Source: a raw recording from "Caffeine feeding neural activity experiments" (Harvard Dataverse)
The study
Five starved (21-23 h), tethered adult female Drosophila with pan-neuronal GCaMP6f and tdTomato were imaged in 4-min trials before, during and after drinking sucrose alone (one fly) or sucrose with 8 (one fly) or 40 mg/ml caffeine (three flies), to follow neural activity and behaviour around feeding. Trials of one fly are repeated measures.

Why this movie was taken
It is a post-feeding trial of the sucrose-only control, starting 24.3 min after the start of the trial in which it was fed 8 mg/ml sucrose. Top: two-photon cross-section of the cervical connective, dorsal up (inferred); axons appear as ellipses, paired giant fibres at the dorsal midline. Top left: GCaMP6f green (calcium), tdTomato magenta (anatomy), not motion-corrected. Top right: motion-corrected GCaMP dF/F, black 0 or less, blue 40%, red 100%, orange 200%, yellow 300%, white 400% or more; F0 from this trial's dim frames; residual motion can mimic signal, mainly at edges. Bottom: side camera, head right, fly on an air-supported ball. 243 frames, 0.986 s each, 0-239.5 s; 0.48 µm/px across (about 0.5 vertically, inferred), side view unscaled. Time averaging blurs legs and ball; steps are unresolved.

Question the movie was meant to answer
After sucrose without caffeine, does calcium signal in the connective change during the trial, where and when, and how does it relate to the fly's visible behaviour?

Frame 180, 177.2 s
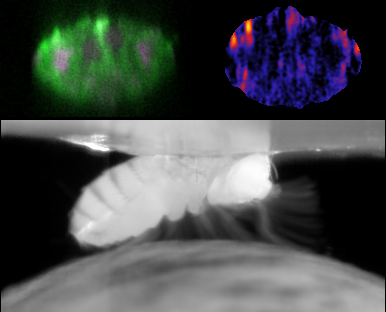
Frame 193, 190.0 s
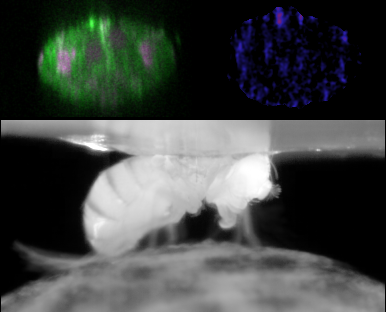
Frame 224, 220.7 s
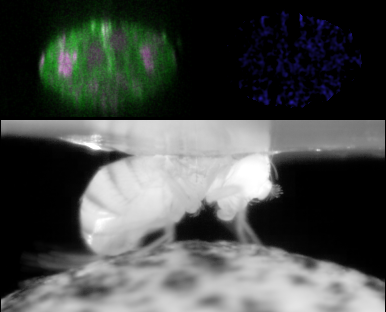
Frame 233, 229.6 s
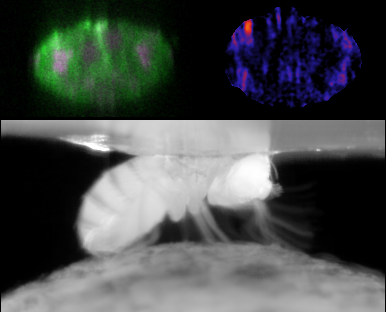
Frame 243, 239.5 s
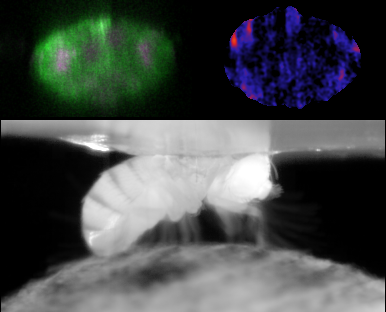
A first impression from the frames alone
A sustained abdomen-curl and hindleg-sweep programme silences the walking-linked axons while the ball still moves. Seen: for about 39 s the fly keeps its abdomen flexed with the tip close to or on the ball, sweeps its hindlegs behind it and stops sweeping its forelegs forward. Dorsolateral and ventrolateral axons stay near standing level at 197.9, 204.9 and 220.7 s although the ball blurs in several frames. They respond again within a frame or two when forward foreleg movement returns at 228-229 s, so bleaching or indicator failure is unlikely. Established: hindleg grooming and ball pushing are separate acts in tethered flies. Inference: these axons carry a walking or foreleg programme, not a general report of leg effort or ball speed. The connective shifts by a few pixels in this state, but notes record unchanged raw GCaMP and tdTomato at these axons.

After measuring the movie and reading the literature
Walking-linked neck fibres quiet while legs move
In one episode in each of two tethered flies, nerve fibres at the sides of the neck that are usually active during walking stayed quiet while the fly, belly curled onto the ball, moved its legs without reaching its front legs forward; a third curled episode, in which the front legs still reached forward, kept those fibres active.

The decisive test is missing: ball speed, direction and leg kinematics cannot be read when each frame averages about one second. What follows is a dissociation seen in two episodes, one in each of two flies, with a third curled episode that does not show it.

Fibres at the sides of the connective light up when this fly walks. For about 39 s it instead held its abdomen flexed on the ball, swept its hindlegs behind and stopped reaching forward with its forelegs. The lateral fibres went quiet although the ball blurred in about nine frames of ten. At matched blur the outer left dorsolateral signal was 0.593 before and 0.015 in the curl. Quiet was complete only from about frame 200; earlier, weak signal accompanied a brief foreleg reach.

Could the display have made this? F0 comes from this trial's dim frames and decoded values stop at zero, so 'zero' and fold changes are partly set by scaling. The raw GCaMP/tdTomato ratio does not depend on that and falls in four of five fibres (AUC 0.94-0.99), weakly in the right ventrolateral (0.78). tdTomato anatomy registers at about 0.99. Averaging cannot create the lateral drop, but it can hide slower stepping: the curl ball stays slightly sharper after matching.

Curling is not what silences the fibres. Four early curled frames and 26 curled, moving frames from the same fly 19 min earlier have strong signal. There the forelegs still swept forward, weakly. Yet foreleg reach alone is also not the answer: in that movie 7 of 8 moving frames with almost no forward foreleg brightness keep signal of 0.87-1.26, and still frames with forward forelegs have only 0.29. A dorsomedial spot, missed by the reader, keeps flashing in the curl, though no more than in walking by raw ratio.

An unfed second fly repeats the quiet for 10 frames: lateral 0.018, with 0 of 69 overlapping matched windows as low. So feeding was not needed in that fly.

The nearest paper, PMC9605690, already reports in this cross-section that descending walk axons encode walking rather than posterior movements; PMC10076225 shows ascending axons mostly encode behavioural state. The source paper links connective activity to walking. Left as new is the sustained, ball-moving curled episode with lateral fibres quiet and a dorsomedial spot active; my search was short.

A walking-state account is best supported (about 0.5), with slower or differently directed stepping the main rival (0.25). Fibre identity, cause and the behaviour's name (grooming, pushing, backward stepping, egg-laying-like posture) are untested. Re-analysis of the 80 fps video would decide.

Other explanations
(1) Slower or differently directed stepping below the fibres' drive: 0.25. For: curl ball somewhat sharper; direction unread, frame tracking ambiguous. Against: quiet at matched blur; blur is only a proxy and saturates.
(2) Fibres specific to forward foreleg reaching: 0.12. For: silence and return follow the sweep on a scale of seconds; foreleg ANs exist (PMC10076225). Against: in sucrose-fly1-cs_feed_after, 7 of 8 moving frames with foreleg brightness <1 still have outer left 0.87-1.26 (calcium decay from neighbouring frames may contribute); main frames 47 and 62 average 0.34; still frames with forward forelegs average only 0.29; unfed fly frame 224 has foreleg 7.7 and lateral 0.00; blur alone beats foreleg alone in four of five lateral fibres (right ventrolateral the reverse).
(3) Plane shift or registration artefact: 0.07. For: connective shifted a few pixels in the curl, width slightly smaller, dorsomedial tdTomato up. Against: tdTomato structure unchanged, raw ratio agrees, second fly repeats.
(4) Curl itself silences: 0.04. Not sufficient: 26 plus 4 curled frames with strong signal.
(5) Bleaching or indicator failure: 0.01; signal returns.
Behaviour label unresolved: hindleg/abdominal grooming, pushing, backward stepping, or egg-laying-like posture (ovipositor contact with bowed abdomen, PMC6549446); no egg seen.

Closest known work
Nearest: PMC9605690 (opened), Aymanns et al. 2022. Same connective cross-section; about 60% of descending axons encode walking, none best explains posterior movements, and walk axons encode walking rather than posterior movements. Left as new: a sustained, curled, ball-moving episode with lateral fibres quiet and a dorsomedial spot still flashing, in pan-neuronal imaging, once in each of two flies. They imaged descending axons only, with rare posterior bouts.
PMC10076225 (opened), Chen et al. 2023: ascending axons encode behavioural state, mostly walking; pushing, hindleg rubbing and abdominal grooming scored separately; foreleg ANs. Sparse lines, rare posterior acts.
PMC6197219 (opened), Chen et al. 2018: walking/grooming maps; dMANs active when all six legs push, an opposite sign for one cell type.
PMC6395010 (opened): brain-wide rise in walking, not grooming. PMC10168698 (opened): forced walking activates the brain like spontaneous walking. PMC6549446 (opened): egg-laying postures, no neural data. PMC10356611 (not opened; abstract): oviDN calcium in egg laying.

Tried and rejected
Proboscis, hindleg streak and foreleg-under-head brightness do not explain dorsomedial flashes in the curl (r -0.02, 0.16, 0.27). Ball direction from frame correlation and blur anisotropy: uninformative. Foreleg-plus-blur model trained on 1-175 overpredicts outer left (0.29 vs 0.01) and inner left (0.28 vs 0.05) but is modest (R2 0.44, 0.43), and it predicts the right ventrolateral level (0.07 vs 0.06), where foreleg plus blur suffice. Moving ball without forward sweep outside the curl in frames 1-175: two frames only. High-caffeine 005: little lateral signal, no test. Not run, no calls left: non-overlapping-window test and ratio for the second fly.

